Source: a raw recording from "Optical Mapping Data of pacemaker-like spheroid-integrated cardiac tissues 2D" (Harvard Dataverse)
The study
The collection maps calcium in engineered neonatal rat ventricular cardiomyocyte tissues (sink) joined to pacemaker-like spheroids (source). A companion 2D set compares source/sink pairings; this movie is from the 3D set, in which two samples were each recorded four times in succession.

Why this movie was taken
It is one of the repeats of a single 3D tissue, not chosen for what it shows. Genetic modification and treatment are unrecorded. The tissue is a rounded rectangle with a neck and tab at right; the tab is only inferred to be the spheroid site. Left panel: raw fluorescence (gamma 0.8). Right panel: dF/F of the same field, black 0 to white 0.3, brighter meaning higher calcium; indicator unknown. 400 frames, 10 ms apart (each averaging two camera frames), cover 15 to 19 s of a 30 s recording. No stimulus is recorded; the tissue is inferred to be unpaced. Pixel size is unknown. dF/F is smoothed and uses a running 3 s 10th-percentile baseline, without camera offset subtraction. There is no motion correction, so movement can alter dF/F at edges; glow outside the tissue is probably scattered light.

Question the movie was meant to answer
Does calcium change in the tissue and tab during this excerpt and, if so, where, when and in what spatial order?

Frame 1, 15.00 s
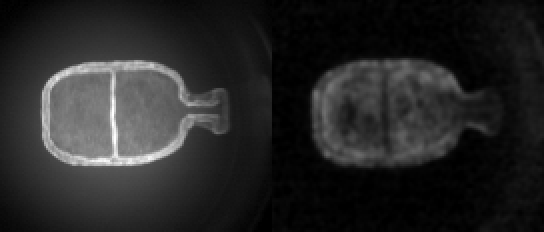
This is an engineered sheet of neonatal rat ventricular cardiomyocytes, the "sink", with a narrow neck leading to a tab where the pacemaker-like spheroid, the "source", probably sits. In such tissue, an action potential opens L-type calcium channels, the entering calcium triggers release from the sarcoplasmic reticulum, and cytosolic calcium rises within tens of milliseconds. SERCA and sodium-calcium exchange then clear it over hundreds. Gap junctions pass the excitation on, so the order of calcium rise traces conduction. A small source must supply enough current to bring a much larger sink to threshold, and a neck can ease or block that handover. With no known pacing, the recording tests whether beats arise spontaneously, and whether they begin in the tab or elsewhere.

At this moment calcium in the main body sits modestly above its running baseline, patchily, while the tab and neck centre are nearer baseline. No wavefront divides active from resting tissue, so the cells may be late in recovering from an earlier beat, or starting a new one; one frame cannot decide. The cross-bar is bright in raw fluorescence but low in dF/F, suggesting mostly static signal, perhaps from scaffold or dense material, rather than high calcium.

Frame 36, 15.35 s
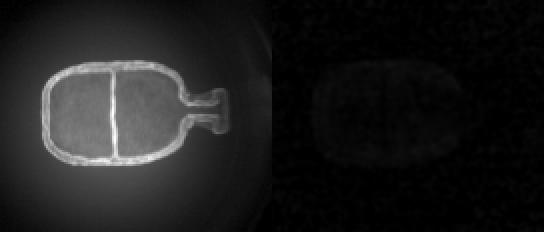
The cardiomyocytes are finishing relaxation from a beat that began before this excerpt, which settles the earlier ambiguity: the calcium seen at 15.00 s was recovery, not a new upstroke. Across the body, dF/F falls smoothly, losing about half its height in the first tenth of a second or so and then tailing toward zero. That shape fits SERCA refilling the sarcoplasmic reticulum while sodium-calcium exchange expels the rest, with removal slowing as calcium falls. In other work, neonatal cells lean on the exchanger more than adult cells do. Indicator unbinding may also stretch the tail.

The patches dim in place with no travelling edge, so they probably reflect local differences in signal size or recovery. The tab and neck merge with background sooner, but they started lower, so this does not establish earlier activation there. By 15.35 s the tissue is almost at its diastolic baseline, and no new beat has begun in tab or body.

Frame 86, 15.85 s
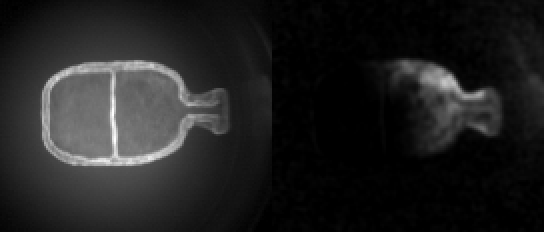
A new beat starts in the tab and spreads through the neck into the body, as expected if the tab holds the pacemaker-like source. Calcium reaches its diastolic floor by about 15.5 s and stays there until about 15.68 s, when the tab's outer wall begins a faint rise. The upper tab joins at about 15.74 s and the upper neck arm at about 15.79 s, while the rest is quiet. The steep upstroke then begins in the upper tab near 15.81 s and runs both ways: into the shoulder, half-risen by 15.84 s, and back into the lower tab. The lower neck arm rises about 30 ms after the upper. By 15.85 s the tab, neck and neck-side half of the body are active, while the far chamber is still at rest. That quiet interval everywhere argues against a wave circulating within the visible tissue.

The source therefore supplied enough current to excite the sink on this beat. Such rapid spread probably reflects action potentials passing through gap junctions, each triggering local calcium release, rather than slow calcium diffusion. The front leads along the upper side, nearly to the cross-bar, as entry through the upper neck arm would produce. The tab's lower dF/F may mean smaller transients or more static signal, including camera offset, which weighs most on dim tissue.

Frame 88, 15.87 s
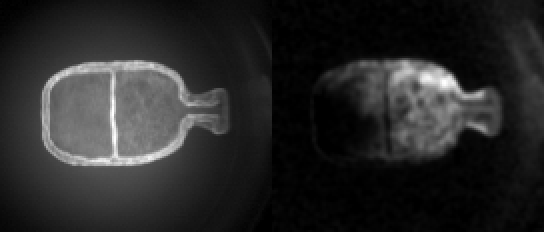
The wave now crosses the cross-bar, so the sink's two chambers behave as one electrically coupled tissue. Within 20 ms, cardiomyocytes fill in most of the neck-side chamber and those beyond the bar begin their calcium rise. The upper side leads again, active almost to the far corner, while the lower far interior is still at rest. The bar itself stays low in dF/F, yet calcium rises on both sides with no pause resolvable at 10 ms. Cells probably connect around, over or through it.

The front is oblique, as expected if excitation entered by the upper side of the neck and fanned outward. The upper rim and the cells just inside it rise within a few milliseconds of each other, so the rim does not show itself as a faster path. The thin outline around the far end is probably not yet calcium: the wall there has already shifted slightly while its cells are at rest, most simply because contracting neck-side tissue pulls on it.

The tab is finishing its own rise while body calcium climbs steeply, consistent with its earlier start. Small dim spots persist in the neck-side chamber as their surroundings rise, perhaps sparse or non-muscle patches that the wave passes around.

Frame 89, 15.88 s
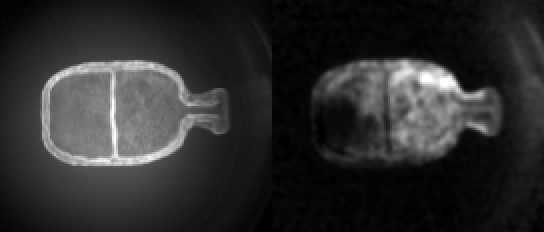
Excitation is closing on the far chamber from its upper side and from the cross-bar, leaving a shrinking pocket of resting cardiomyocytes toward the lower far wall. In 10 ms, calcium rises strongly along the upper side to the far corner and across the interior beside the bar, and more weakly along the lower rim, while cells deeper toward the far end remain near diastolic level.

The upper corner's signal is now a broad band rather than a thin outline, so calcium release there is real, although the faint lower far-end edge remains uncertain because the wall is moving. The rim does not run ahead of its surroundings: the upper rim rises within a few milliseconds of the cells beside it, and the lower rim near the bar lags them slightly. An oblique front fanning out from the upper neck, passed cell to cell through gap junctions, therefore explains the pattern more simply than a fast peripheral path.

A dim notch persists beside the middle of the bar as cells around it rise, so activation there is locally delayed or weak. The neck-side chamber still brightens, while the tab barely changes.

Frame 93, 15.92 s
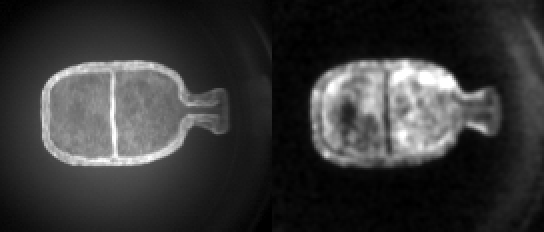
Excitation has now reached nearly the whole sink, and the event changes from spread to a calcium climb in place. By 15.90 s cardiomyocytes along the upper and middle far wall are well into their rise, and the lower far wall follows within about 10 ms, leaving only a small mid-chamber patch dark. After that the pattern barely moves and only brightens, as expected once most cells have fired and sarcoplasmic reticulum release is still outpacing removal.

The far end activates mainly from its upper corner downward, with the wall and the cells just inside it rising together. The last cells lie along the lower far wall and in the lower far interior, where excitation coming down the far end probably meets the front crossing from the bar. Colliding fronts normally die out because each meets refractory cells. A broad band of tissue now rises at the far end, so this is real calcium release rather than motion alone.

The central patch and the notch beside the bar rise slightly but keep their shape, which now favours small transients, perhaps from sparse or non-muscle cells, over simple delay. The tab hardly changes.

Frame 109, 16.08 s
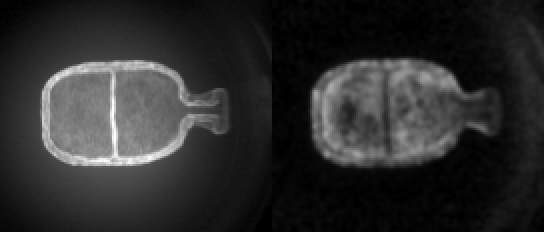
The sink passes its calcium peak and starts relaxing, as removal by SERCA and sodium-calcium exchange overtakes release. Cardiomyocytes in the neck-side chamber are already at or near their maximum at 15.92 s and begin to dim by about 15.97 s. The far wall and its upper corner hold their peak slightly longer, through about 15.97 s, then fall too. By 16.08 s, signal in the body has dropped by about 40%, and the strong difference between chambers has nearly gone, with tissue beside the neck now dimmer than the far rim. Recovery thus roughly follows activation order, as expected if each cell runs a similar transient from its own start time, though faster local removal could contribute.

The central far-chamber patch never catches up while its neighbours peak and decay. That weakens the late-activation idea and favours small transients, probably from sparse or non-muscle cells. The tab also fades, and no second upstroke appears there.

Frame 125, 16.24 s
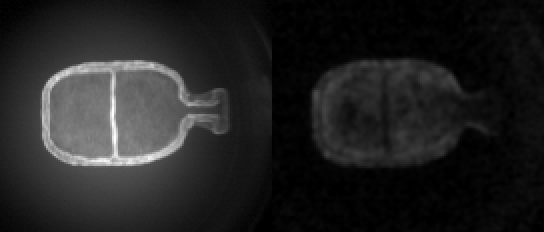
The cardiomyocytes are now well into diastolic relaxation, with calcium removal far outpacing any remaining release. Body dF/F roughly halves again in about 0.12 s, then falls more slowly to about a quarter of its peak by 16.24 s, much like the decay at the start of the excerpt. SERCA and the sodium-calcium exchanger probably share this clearance, but the signal cannot separate them.

The sink dims in place and its patches largely keep their relative brightness. Most cells therefore seem to recover at similar fractional rates, so the patchiness mainly reflects signal size. The central far-chamber patch fades slightly more slowly than its neighbours but shows no late rise, making delayed activation there unlikely.

The tab falls toward background somewhat ahead of the body, from a lower level and after an earlier start, so faster removal is not shown. The line persisting along the neck's lower edge decays by nearly the same fraction as the body, so it is probably ordinary recovery in a strip of larger transients beside the weak tab. With no secondary rise anywhere, there is no sign of re-entry or an extra beat.

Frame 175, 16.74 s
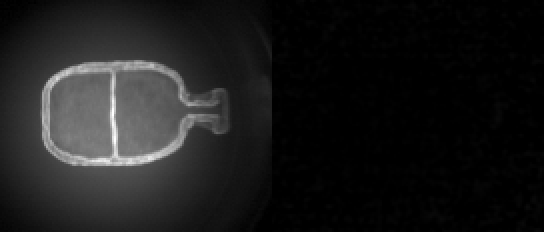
The cardiomyocytes complete their relaxation and return to diastole. The body's remaining calcium signal dims in place, is barely visible by 16.49 s, and merges with background by about 16.57–16.66 s, roughly 0.9–1.0 s after the tab first rose. SERCA and sodium-calcium exchange have probably restored resting calcium, although zero here means the running baseline, not absolute calcium. The contrast between patches disappears with the signal, again pointing to differences in transient size rather than separate late activity. The line along the neck's lower edge fades in step with the body, as ordinary calcium recovery would.

The sink fires no beat of its own in this pause, consistent with its waiting for the source. The tab may be slowly depolarizing toward its next discharge, but voltage is not recorded. At 16.74 s a trace at its outer edge barely exceeds background flicker; it could be the next beat starting, but this frame alone cannot establish that.

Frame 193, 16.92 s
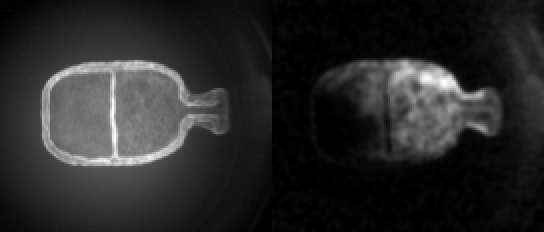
The tab fires a second beat and again captures the sink, which strengthens its identification as the pacemaker-like source. The trace at its outer edge was the start: it persists at 16.77 s, spreads into the upper tab by about 16.80 s and reaches the upper arm of the neck by about 16.84 s, while the body is still at rest. Excitation then accelerates, entering the neck-side shoulder by 16.89 s and crossing the bar by 16.92 s. The slow phase within the tab may reflect weakly coupled cells, since calcium waves crossed TBX18 pacemaker spheroids more slowly than control spheroids [PMC6864514], though this tissue's modification is unknown. Pacemaker calcium release before the full action potential, known from sinoatrial cells [PMC5612473], is another possibility; smoothing could stretch it.

The lower neck arm rises about 35 ms after the upper one, so entry is asymmetric. That alone could account for the upper-side lead in the body. The far interior awaits activation, much as at 15.87 s, giving an interval of about 1.05 s and a repeatable route. Dim spots also recur in the neck-side chamber, favouring fixed tissue differences over chance.

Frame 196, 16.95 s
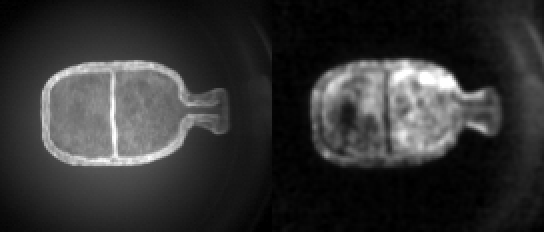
The sink nearly completes its second activation along essentially the same path as the first. Within about 30 ms, the front sweeps obliquely through the far chamber, from the upper corner down the far end and outward from the cross-bar, and the lower rim fills in as well. By 16.94–16.95 s the central patch and the notch beside the bar stand out as dark, but the lower far wall is only about a third of the way up and the far wall about half, so those cells are the last to join. Elsewhere spread has given way to calcium release within cells already excited.

A repeat about 1.05 s later makes the route a property of the tissue, probably its asymmetric entry from the neck together with local coupling and thickness, rather than chance. It also shows that the pause was long enough for the cells to regain excitability and to refill the sarcoplasmic reticulum at least enough for another release.

The central patch and notch recur in the same places, again favouring local cells with small transients, or few muscle cells. A dark line just inside the far rim probably marks the wall's inner border, where low signal or motion could contribute, rather than conduction block, since tissue on both sides rises.

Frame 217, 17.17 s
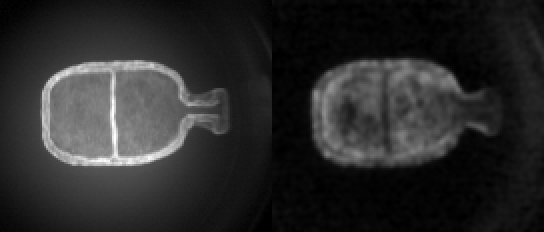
The sink tops out its second calcium transient and turns to relaxation on nearly the same schedule as the first, about 1.05 s later. Cardiomyocytes in the neck-side chamber are at or near peak by 16.98 s and dimmer by 17.03 s. The far wall and lower far edge, among the last regions to rise, still climb strongly to 16.98 s, peak near 17.01 s and hold most of that height at 17.03 s.

By 17.17 s body signal has fallen to about half its peak, as SERCA and sodium-calcium exchange outpace release. The far rim again outlasts tissue beside the neck, supporting recovery in roughly activation order.

The central patch again shows no delayed upstroke while its neighbours decay, as expected of a fixed low-signal region. The tab fades without firing again. Its lower neck edge stays brighter because its transient is larger, while falling by nearly the same fraction as the body.

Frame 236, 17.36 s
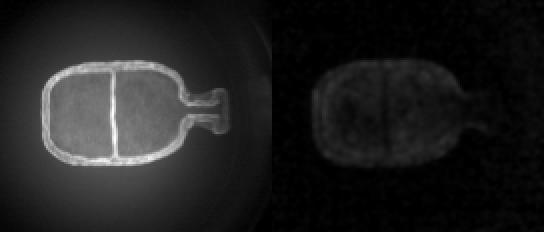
The cardiomyocytes are clearing the second beat's calcium much as they cleared the first, so removal, like the activation route, looks repeatable. Body dF/F falls by roughly half in the first 0.12 s and to about a sixth of its peak by 17.36 s. This fits SERCA and sodium-calcium exchange working ever more slowly as calcium drops. The two beats reach the same average height to within 1% and take the same time to fall to a quarter, so calcium handling seems to keep up with this roughly one-per-second rhythm, though two beats are too few to exclude subtle alternation.

The far rim and the bright spots in the neck-side chamber dim in place, and the central far-chamber patch stays low without a late rise, so the mosaic again looks like fixed differences in transient size. The tab, which started earlier and lower, is fading slightly ahead of the body, while the line at the neck's lower edge tracks the body's recovery. Neither tab nor body shows a new upstroke, so there is no sign of re-entry or an early extra beat.

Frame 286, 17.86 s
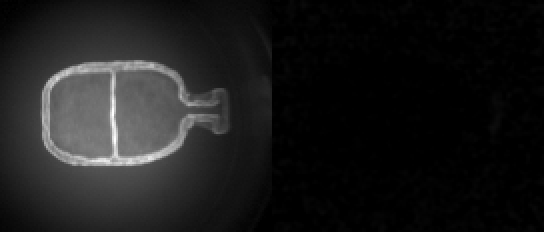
The sink completes its second relaxation and falls quiet, while the tab begins a faint new rise that is probably a third beat. The cardiomyocytes' remaining calcium signal fades in place, leaving only a bare outline by 17.61 s and nothing distinguishable by about 17.69–17.78 s, a slow tail like the first beat's as SERCA and sodium-calcium exchange finish clearance. The line on the neck's lower edge fades with the body and is lost by about 17.65 s, so it again belongs to recovery rather than a new discharge.

A faint signal follows the tab's outer wall from about 17.82 s and is clear by 17.86 s, absent at 17.78 s, while neck and body stay at baseline. It lies where the second beat's trace began, which suggests that the same pacemaker-like cells lead again. Such cells may reach threshold through inward pacemaker current, calcium release feeding the exchanger, or both, but calcium alone cannot separate these. Trace to trace, this cycle is about 1.08 s, perhaps slightly longer than the last, and capture of the sink is not yet shown.

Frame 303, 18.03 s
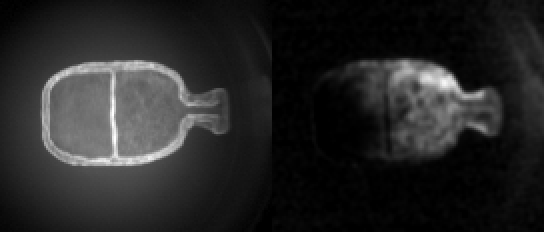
The tab's faint signal was indeed the start of a third beat, and the source captures the sink again. Calcium creeps along the tab's outer wall and into its upper part from 17.86 to 17.95 s, then strengthens in the upper neck arm by 17.97 s. The body fires abruptly after that: the shoulder and upper rim by 18.00 s, then most of the neck-side chamber and part of the tissue beyond the bar by 18.03 s. A small source charging a large sink could produce this slow-then-fast pattern, although slow pacemaker depolarization or smoothing could contribute.

The body's cycle lengthens from about 1.05 to 1.11 s. The last step, from the upper tab's rise to the shoulder's, stays near 0.08 s, so handover is unchanged. The extra time lies before it, in a longer pause, a slower creep along the outer wall, or both; the wall's faint onset is too uncertain to apportion them.

The lower neck arm is still dim at 18.00 s, when cells at the neck's mouth are already active, so it is not the leading entry route. The dim spots recur, and the far interior still awaits activation.

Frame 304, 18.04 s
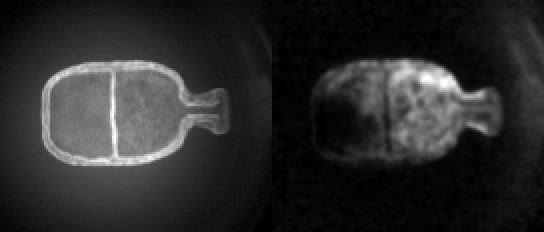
The third beat now invades the far chamber, again led by its upper side. Within 10 ms, calcium rises in a broad band of cardiomyocytes along the upper rim to the far corner and through the upper interior beyond the cross-bar. The lower rim rises only faintly, and the lower far interior stays near diastolic level. This matches the first beat's pattern at 15.88 s, about 2.16 s earlier, so the longer source cycle has delayed the wave without visibly rerouting it.

The front is lopsided rather than closing evenly from both edges, with the lower far end due last. Preferential entry through the upper neck arm is probably enough to explain the tilt, since the upper rim rises with the interior cells beside it rather than clearly ahead of them.

The notch beside the bar stays low while calcium rises above it and, more weakly, below it, as expected of excitation passing around a fixed low-signal region. The neck-side chamber still brightens in place as release continues, while the tab scarcely changes.

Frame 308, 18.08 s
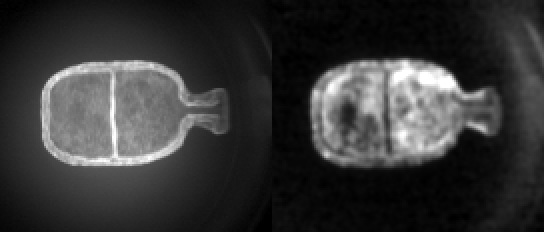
The third wave finishes invading the sink, and activity again shifts from spread to a calcium climb in place. By 18.05 s cardiomyocytes have risen along the upper far wall and, more weakly, at the lower far corner, while the stretch of wall between them is still near rest. That stretch fills from 18.06 s and is the last to reach half its height. Excitation coming down the far end probably meets the front crossing from the bar there, where each would run into refractory cells and die out. The corner's slightly early rise need not mean a separate route, since the lower rim leading to it rises no sooner and wall movement may add to the signal.

From 18.06 to 18.08 s the pattern hardly moves but keeps brightening, as expected while sarcoplasmic reticulum release still outpaces removal. The upper far corner climbs strongly. The central patch and the area beside the bar's lower half lag in amplitude but keep their shape for a third beat, supporting fixed low-signal tissue. The longer source cycle has not visibly impaired capture, and the tab shows little further rise.

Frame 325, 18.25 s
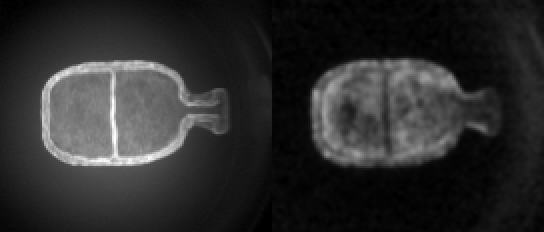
The sink passes its third calcium peak and begins relaxing, as SERCA and sodium-calcium exchange overtake release. Most cardiomyocytes in the neck-side chamber peak near 18.08–18.11 s and are dimmer by 18.14 s. The far wall and lower far corner climb until about 18.12 s and keep nearly all of that height at 18.14 s before fading. By 18.25 s body signal has fallen by about 40%, and the far rim again outlasts tissue beside the neck, so recovery once more roughly follows activation order.

Timing stays about 2.16 s behind the first beat, so the slightly longer cycle has not obviously altered release or removal. The three beats reach the same average height to within 1%, so large beat-to-beat alternation is unlikely, though the brightest shoulder cells exceed the display range and could hide amplitude differences.

The central patch and the area beside the bar's lower half fade without a delayed upstroke, again favouring weak transients. The tab dims without refiring, and its lower neck edge, with its larger transient, falls by nearly the same fraction as the body.

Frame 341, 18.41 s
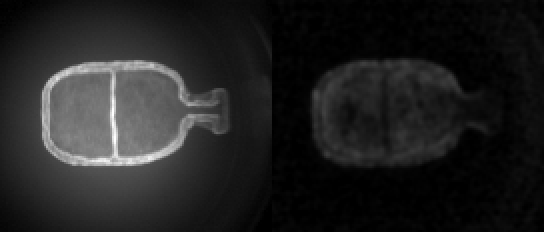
The cardiomyocytes continue clearing the third beat's calcium, with removal by SERCA and sodium-calcium exchange now well ahead of any remaining release. Body dF/F falls by roughly half by about 18.37 s, then more slowly to about a fifth of its peak at 18.41 s. The first beat left a similar residue at 16.24 s, about 2.17 s earlier, so three relaxations now look alike, and the slightly longer third cycle has not visibly changed clearance.

The sink dims in place. The far rim and the bright shoulder cells stay relatively strong, and the central patch and the area beside the bar's lower half stay weak, again pointing to fixed differences in transient size.

The tab keeps about 15% of its peak, slightly ahead of the body in its decay, and signal remains along both neck edges, more clearly the lower. The upper edge activated first and has decayed further, and both fall by fractions between those of tab and body, so this is probably ordinary recovery from larger transients, with at most a small part from movement. No new upstroke appears, so there is no sign of re-entry or an extra beat.

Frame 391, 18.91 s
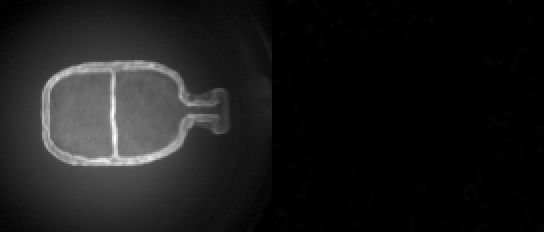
The cardiomyocytes finish their third relaxation and the whole tissue enters diastole. The body's remaining calcium signal fades in place, leaving only a bare outline by 18.66 s and nothing clear of background by about 18.74–18.83 s. This is again about 2.16 s behind the first beat, so clearance, probably by SERCA and sodium-calcium exchange, keeps the same slow tail despite the longer third cycle. The mosaic disappears with the signal. The neck-edge lines fade in step with it and are lost by about 18.7 s, tying them once more to ordinary recovery.

The tab is still silent at 18.91 s, about 1.09 s after its third-beat trace began, so the source has not visibly sped up. Its cells may be drifting toward threshold, but a voltage drift without calcium release would not show, and signal below the running baseline is hidden. The sink again fires nothing by itself during the pause, as expected if it follows the tab.

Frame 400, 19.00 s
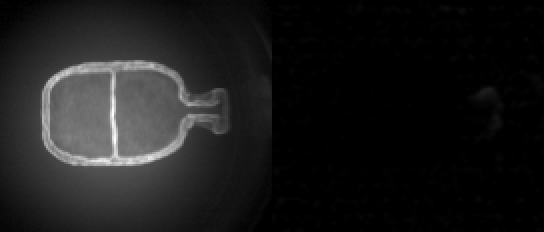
The tab begins a fourth beat, so the source keeps its rhythm and starts from much the same place. A faint calcium rise appears along its outer wall at about 18.92–18.93 s, barely grows until 18.95 s, then takes hold in the upper tab by 18.97 s. By 19.00 s the upper tab is strongest and signal edges toward the upper neck arm, while the lower arm and whole body remain at rest. With the sink not yet active, its contraction is an unlikely cause of this signal.

The slow start again suggests pacemaker-like cells drifting to threshold and recruiting neighbours through gap junctions, though smoothing could stretch it. Measured at the outer wall or the upper tab, the onset comes about 1.06–1.1 s after the third, close to the earlier cycles of about 1.05–1.1 s.

The excerpt ends before handover. Three beats visibly spread from tab through neck to body, with the upper side leading; capture on this fourth is likely but unseen.

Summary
The tissue acts as a small pacemaker driving a larger cardiomyocyte sheet. The tab, probably the spheroid, discharges roughly once a second. Excitation passes through the neck, probably via gap junctions, and the sink's cells release calcium and then clear it, presumably through SERCA and sodium-calcium exchange. The excerpt opens at 15.00 s during recovery from an earlier beat, and the tissue is quiet from about 15.5 s until the tab's outer wall begins to rise near 15.68 s. The wave fills most of the sink by 15.92 s. Second and third beats follow, with faint tab onsets near 16.74 and 17.82 s and broad sink activation by 16.95 and 18.08 s. Each wave sweeps obliquely from the upper neck side, reaches the lower far chamber last, and falls to half its peak in about 0.17 s and to a few percent in just over half a second. Body cycles last about 1.05 and 1.11 s, and the three beats have the same average height to within 1%. A fourth tab rise starts at about 18.92 s, but the excerpt ends before it reaches the body. No re-entry or independent sink beat is seen.

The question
Yes, calcium changes in both tissue and tab. On three beats it rises first along the tab's outer wall, then in the upper tab, the upper neck arm, the neck-side shoulder and chamber, tissue beyond the cross-bar, and finally the lower far chamber and wall; the lower neck arm follows the upper by about 30 ms. Frames at 15.68–15.92, 16.74–16.95 and 17.82–18.08 s show this order; 18.92–19.00 s shows a fourth start in the tab. The order repeats from beat to beat within about 2 ms, and the same order appears in the sample's other three recordings. The movie answers when, where and in what order clearly. It is less certain about the faint tab onset, which is known to about 20–30 ms, and about edges, which move slightly. It cannot confirm that the tab is the spheroid, or show voltage or mechanism.

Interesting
1. Calcium creeps through the tab for about 0.15 s before the shoulder begins to rise, and the sink then activates within about 70 ms. The last step, from upper tab to shoulder, stays near 0.08 s on every beat, while the earlier creep along the outer wall varies. This may reflect slow pacemaker depolarization, weak coupling within the source, or source-sink loading at the neck; in related cultures, TBX18 spheroids conducted slowly, and limiting their contact with the sink helped them drive it [PMC6864514]. The delay is fairly certain, its cause is not. Unsmoothed voltage and calcium mapping across different neck widths, with partial gap-junction block, could separate these.

2. The upper-side lead and late lower far wall recur on all three beats, so the route is probably structural. Asymmetric entry through the upper neck arm is the simplest explanation: the rim rises with the interior beside it on the upper side and slightly after it along much of the lower side, which argues against a fast rim path. I am confident in the repeat and in the arm order, less so in why the upper arm leads. Pacing from the lower neck or far end, then staining connexin-43 and actinin, would test it.

3. A central far-chamber patch stays weak on every beat, at roughly 40% of the body's average signal, without firing late. Its resting fluorescence matches its neighbours', so few muscle cells or poor calcium release are likelier than extra static signal. Its persistence is fairly certain, its identity unknown. Higher-resolution imaging, caffeine-evoked release and cardiomyocyte and fibroblast staining could distinguish these.

